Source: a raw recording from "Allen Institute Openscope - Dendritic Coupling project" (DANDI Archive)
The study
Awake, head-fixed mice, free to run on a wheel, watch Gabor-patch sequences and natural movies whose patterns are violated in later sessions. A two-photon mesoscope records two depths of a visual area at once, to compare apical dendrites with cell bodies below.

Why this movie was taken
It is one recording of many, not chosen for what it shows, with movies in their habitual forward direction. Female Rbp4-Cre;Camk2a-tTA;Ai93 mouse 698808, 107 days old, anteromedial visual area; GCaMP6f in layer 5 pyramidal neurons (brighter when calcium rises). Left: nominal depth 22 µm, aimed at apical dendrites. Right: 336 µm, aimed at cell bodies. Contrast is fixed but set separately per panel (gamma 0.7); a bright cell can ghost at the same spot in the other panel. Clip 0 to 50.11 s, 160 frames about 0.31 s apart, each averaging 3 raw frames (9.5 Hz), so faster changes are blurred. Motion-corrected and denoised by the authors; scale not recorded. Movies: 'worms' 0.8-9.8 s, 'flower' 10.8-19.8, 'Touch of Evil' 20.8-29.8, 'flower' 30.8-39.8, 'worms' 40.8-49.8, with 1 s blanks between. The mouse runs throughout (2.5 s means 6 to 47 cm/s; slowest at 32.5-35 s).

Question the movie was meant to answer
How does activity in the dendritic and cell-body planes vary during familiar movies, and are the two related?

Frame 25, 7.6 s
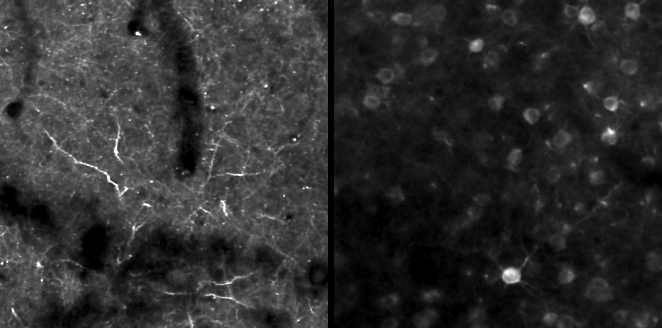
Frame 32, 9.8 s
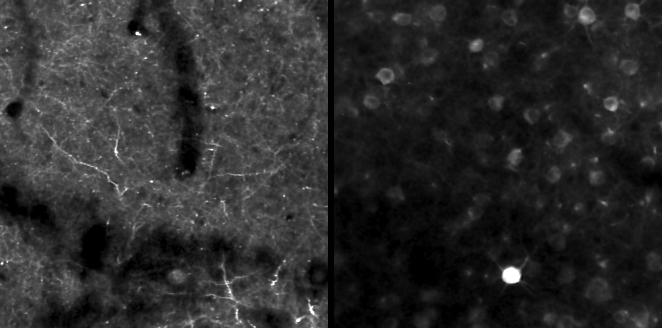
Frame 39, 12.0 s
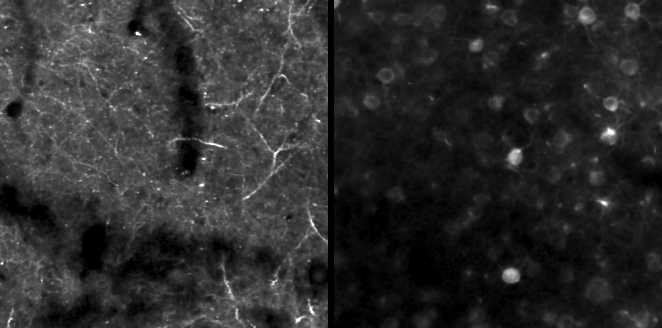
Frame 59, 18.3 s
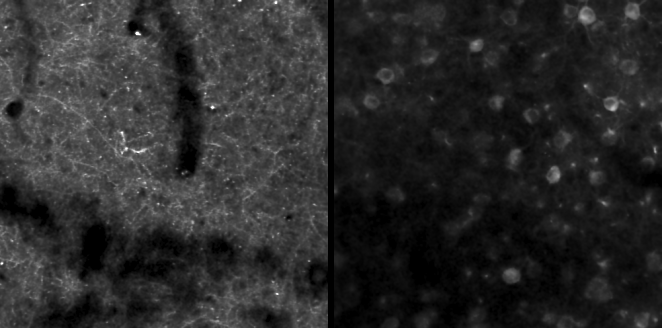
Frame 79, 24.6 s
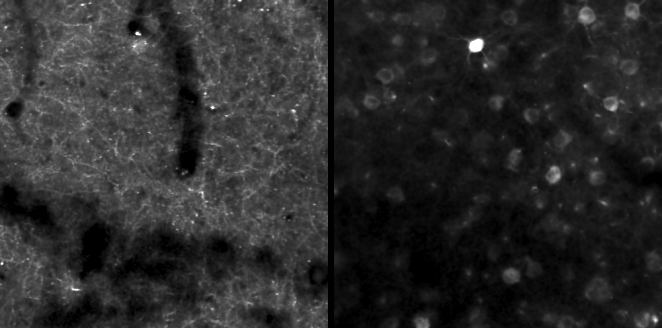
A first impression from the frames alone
One neuron and the same widespread tuft pattern recur 38 s apart. Seen: when this soma flares at 7.6 s and again at 45.4-45.7 s, almost the same separated segments light on both sides of the vessels, together with the same basal dendrites, and they fade together. Established: strong layer 5 bursts can accompany tuft-wide dendritic calcium spikes. Inference: the gaps are one tree weaving through a thin optical plane, giving a functional reconstruction of a tuft without a trunk. The 47.6 s soma re-rise without the tree suggests that this cell can also fire without engaging the imaged tuft.

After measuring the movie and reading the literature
One neuron relights the same dendrite tree
In five of five strong flares of one deep nerve cell in a mouse's visual cortex, three in this clip and two a week later, nearly the same scattered pieces of dendrite near the brain surface lit with it, so most of the pieces probably belong to that cell.

Layer 5 pyramidal neurons send a trunk from a deep cell body to a tuft near the surface, and a thin optical plane shows only pieces of that tuft. Do the pieces that flare here belong to the cell body that flares with them? The decisive test, a z-stack following the trunk, does not exist for this file, so the answer rests on co-activity in one neuron of one mouse.

The recurrence is real. The soma flares at 7.6 s, 9.1 s and 45.4 s, and the same superficial segments brighten in 3 of 3. Onset maps of the two episodes correlate 0.82; no other moment exceeds 0.16. Two of 16 segments stayed dark at 9.1 s. In this clip no other deep spot follows the tree as well. Crosstalk leaves a disc-shaped ghost of the soma and cannot draw the branches.

The strongest test lies outside the clip. Seven days later, with the mouse still instead of running, the same soma has two strong peaks, and the tree lights in 2 of 2. The registered map correlates 0.74 against a shifted-map maximum of 0.09, and 15 of 16 segments return; one does not. Other deep spots also follow the tree closely in that movie. Some lie on the soma's own processes, not all were traced. A recording 21 days earlier held no strong flare of this cell and cannot test it.

So most of these segments are very probably one tuft that fills widely when its cell fires strongly. Averaging and denoising blur timing but are unlikely to create the same branched map in two recordings. The mechanism, dendritic calcium spike or back-propagating burst, is untested.

The claim that the cell re-fires at 47.6 s without its tuft is overstated. The soma is clipped on display; unsaturated pixels around it rise by only one seventh to one quarter as much as in the strong flares. The tree does not brighten, but its fading pauses, leaving a small tree-shaped response of 5.5 quiet SD, about a quarter of the usual tuft response per unit soma rise. One late peak a week later is also weakly followed, whereas two other late peaks are followed normally. Event size is the simplest account.

Little is new in kind. In primary visual cortex, layer 5 tuft branches fire together and with their soma, and weaker somatic events often fail to reach the tuft (PMC6974354). No paper from this dataset was found. What remains is one soma-tuft pair in the anteromedial area, picked out by activity and recovered a week later: useful for analysing these recordings, modest as a finding.

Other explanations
1. Several neurons firing together. For: no trunk; one segment drops out a week later; other deep spots correlate in that movie. Against: 5 of 5 strong peaks, same map a week apart, no rival soma in the main clip. About 6%.
2. Another, unseen neuron owns the tree and is coupled to this soma. Not excluded without a z-stack. About 3%.
3. Processing artefact. Crosstalk copies a shape to the same spot and cannot make this branched pattern. Averaging 3 raw frames and the authors' denoising can smear times, pre-onset ramps and decays by frames (inference) but are an unlikely source of the same branched map in two separate recordings. A fixed excerpt could over-represent active moments; it does not make the pairing. About 1%.
4. For the re-rise: soma fires with no tuft involvement. For: no outright brightening. Against: 5.5 SD decay-corrected response of tree shape. About 15%.
5. For the re-rise: clipping, neighbouring neurites in the rim, indicator nonlinearity or the assumed decay create the low gain. About 20%.

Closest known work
Nearest: PMC6974354 (opened). Layer 5, awake mouse V1: branches of one tuft correlate about 0.92, branch-specific events under 3%, tuft highly coupled to soma, tuft event frequency about 62% of somatic, loss depending on amplitude. Same: wide tuft events with the soma, weaker tuft response to some somatic events. Differs: V1, identified neurons, planes imaged semi-simultaneously about 170 um apart or independently. Left as new: an example in AM, densely labelled, soma and tuft about 310 um apart in nominal depth, the pair found by activity and recovered 7 days later.
PMC11677229 (opened): tuft-wide events tracked longitudinally in barrel cortex, pixels clustered by correlation; no paired soma in the passages read.
PMC10192216 (opened): discontinuous dendrite ROIs and matching over days; somata in separate recordings.
PMC13537764 (opened): correlated segments merged into putative tufts; warns that hemi-trees may be independent.
PMC10860604 (opened) and PMC10244179 (opened): lack of same-neuron recording; global tuft events accompany somatic activity.
PMC13050696 (abstract only): back-propagation attenuation is variable and activity-dependent.

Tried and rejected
Stimulus phase: all three episodes fall in 'worms' presentations, at about 6.8, 4.6 and 6.1 s, the last a reversed-then-forward version; three is too few for selectivity. Running is not required: the mouse was still in rec_15985791. Tree leads soma: half-rise 0.2-0.4 frame earlier in the two episodes, equal at frame 30, below the time resolution. Complete one-to-one coupling: of 12 soma events above 5 SD in both movies, 10 have a tree response above 5 SD; the two without (frame 87 here, frame 21 there) are tiny, rim 0.006-0.008. Ghost ramp before onset in the left panel: absent from the direct soma trace, not used. Automatic pairing in all movies: 5-8 candidates above null in this mouse, not exclusive, ranks a non-soma spot first in rec_15985791 and fails in other mice.

